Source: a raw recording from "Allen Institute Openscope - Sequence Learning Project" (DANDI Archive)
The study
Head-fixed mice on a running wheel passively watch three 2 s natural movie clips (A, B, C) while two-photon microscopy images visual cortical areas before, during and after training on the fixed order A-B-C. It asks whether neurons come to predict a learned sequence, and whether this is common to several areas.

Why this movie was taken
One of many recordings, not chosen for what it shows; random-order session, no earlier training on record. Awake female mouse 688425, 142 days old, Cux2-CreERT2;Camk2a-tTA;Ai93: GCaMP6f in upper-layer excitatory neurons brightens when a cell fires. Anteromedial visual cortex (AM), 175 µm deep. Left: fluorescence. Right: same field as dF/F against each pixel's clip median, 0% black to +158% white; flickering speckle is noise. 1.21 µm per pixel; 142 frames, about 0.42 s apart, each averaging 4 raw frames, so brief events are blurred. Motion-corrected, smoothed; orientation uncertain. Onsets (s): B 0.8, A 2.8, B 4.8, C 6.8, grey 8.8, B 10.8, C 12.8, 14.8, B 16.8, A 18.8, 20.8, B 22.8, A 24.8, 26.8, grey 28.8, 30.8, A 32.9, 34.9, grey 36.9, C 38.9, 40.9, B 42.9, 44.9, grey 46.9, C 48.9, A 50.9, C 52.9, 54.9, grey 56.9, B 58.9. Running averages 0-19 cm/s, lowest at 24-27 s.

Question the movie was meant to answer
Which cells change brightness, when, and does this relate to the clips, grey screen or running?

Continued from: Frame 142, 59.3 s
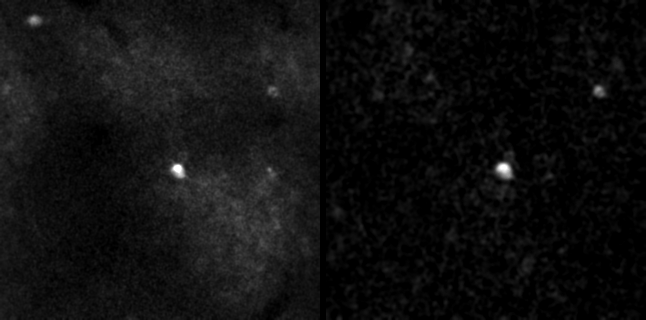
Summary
Excitatory layer 2/3 neurons of AM fire sparsely. Spikes admit calcium and brighten GCaMP6f, whose decay outlasts firing. Small groups are active while most neurons stay near their medians, and many small groups return at the same moment of a clip. The three somata active at 0.0 s, 1.2 s into C, belong to such a group.

Two neurons produce the largest events. The corner neuron bursts at about 4.6-5.5, 9.3-10.1, 20.6-21.9, 31.1, 34.9 and 52.6-53.0 s, with smaller rises at 18.9 and 57.2 s. The central neuron bursts at about 10.1, 20.2, 22.7, 32.4 and 58.1 s. Strong bursts fill their dendrites, probably through backpropagating spikes. The dendrites empty within a frame or two, while somatic calcium drains over seconds.

New firing is rare from about 24 to 30 s. The movie ends with the central soma draining and a side-edge soma active just after grey (59.3 s).

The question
The movie answers the clip part well. About 45% of bright spots (57 of 125, some of them dendrites) depend on stimulus and phase more than shuffled labels allow, against about 5% expected. Six sources form a C group: at least three are active 1.0-1.2 s into seven of nine C clips (such as 0.0, 13.9 and 40.0 s) and never together outside C. One soma fires 0.5-1.0 s into all seven testable B clips, though only at noise level in two (5.5 and 45.9 s). Two others fire as several B clips end, and one fires 0.8-1.0 s into three of eight A clips. An edge neuron fires 0.3-0.8 s into most C clips. A side-edge soma follows four of five changes from grey to a clip.

The central neuron bursts in three of six 2 s grey presentations and two of eight A clips, so neither triggers it reliably. Running is unresolved: quiet overlaps the stop at 24-27 s but outlasts it, under A clips and grey that often recruit few cells.

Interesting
First, calcium leaves thin dendrites before the soma after all five central bursts, and corner bursts look similar. Larger somatic volume is expected to slow decay (PMC6664352). I am fairly confident, although display saturation and noise exaggerate the contrast. Faster imaging of unclipped fluorescence would test it.

Second, clip responses keep their timing while their strength varies independently: different C-group cells lead at 13.9, 40.0 and 53.8 s. In V1, movie episodes likewise have stable timing and unstable gain (PMC8397750). In the same field four days later, the B soma fires in all six B clips, but most of the C group is weak or absent. I am confident of the timing, but not whether gain, focus or training explains the later loss. Many repeats with matched focus would test it.

Third, a corner rise precedes all five central bursts, by 0.4 to 1.3 s, and several corner bursts start as A ends. Shared internal drive is possible, but my confidence is low. In the later recording the central neuron also bursts during B and C, without the corner cell and with the mouse still, so running, grey or a fixed corner-to-central relay is not required. Pupil and running traces over many bursts would test it.

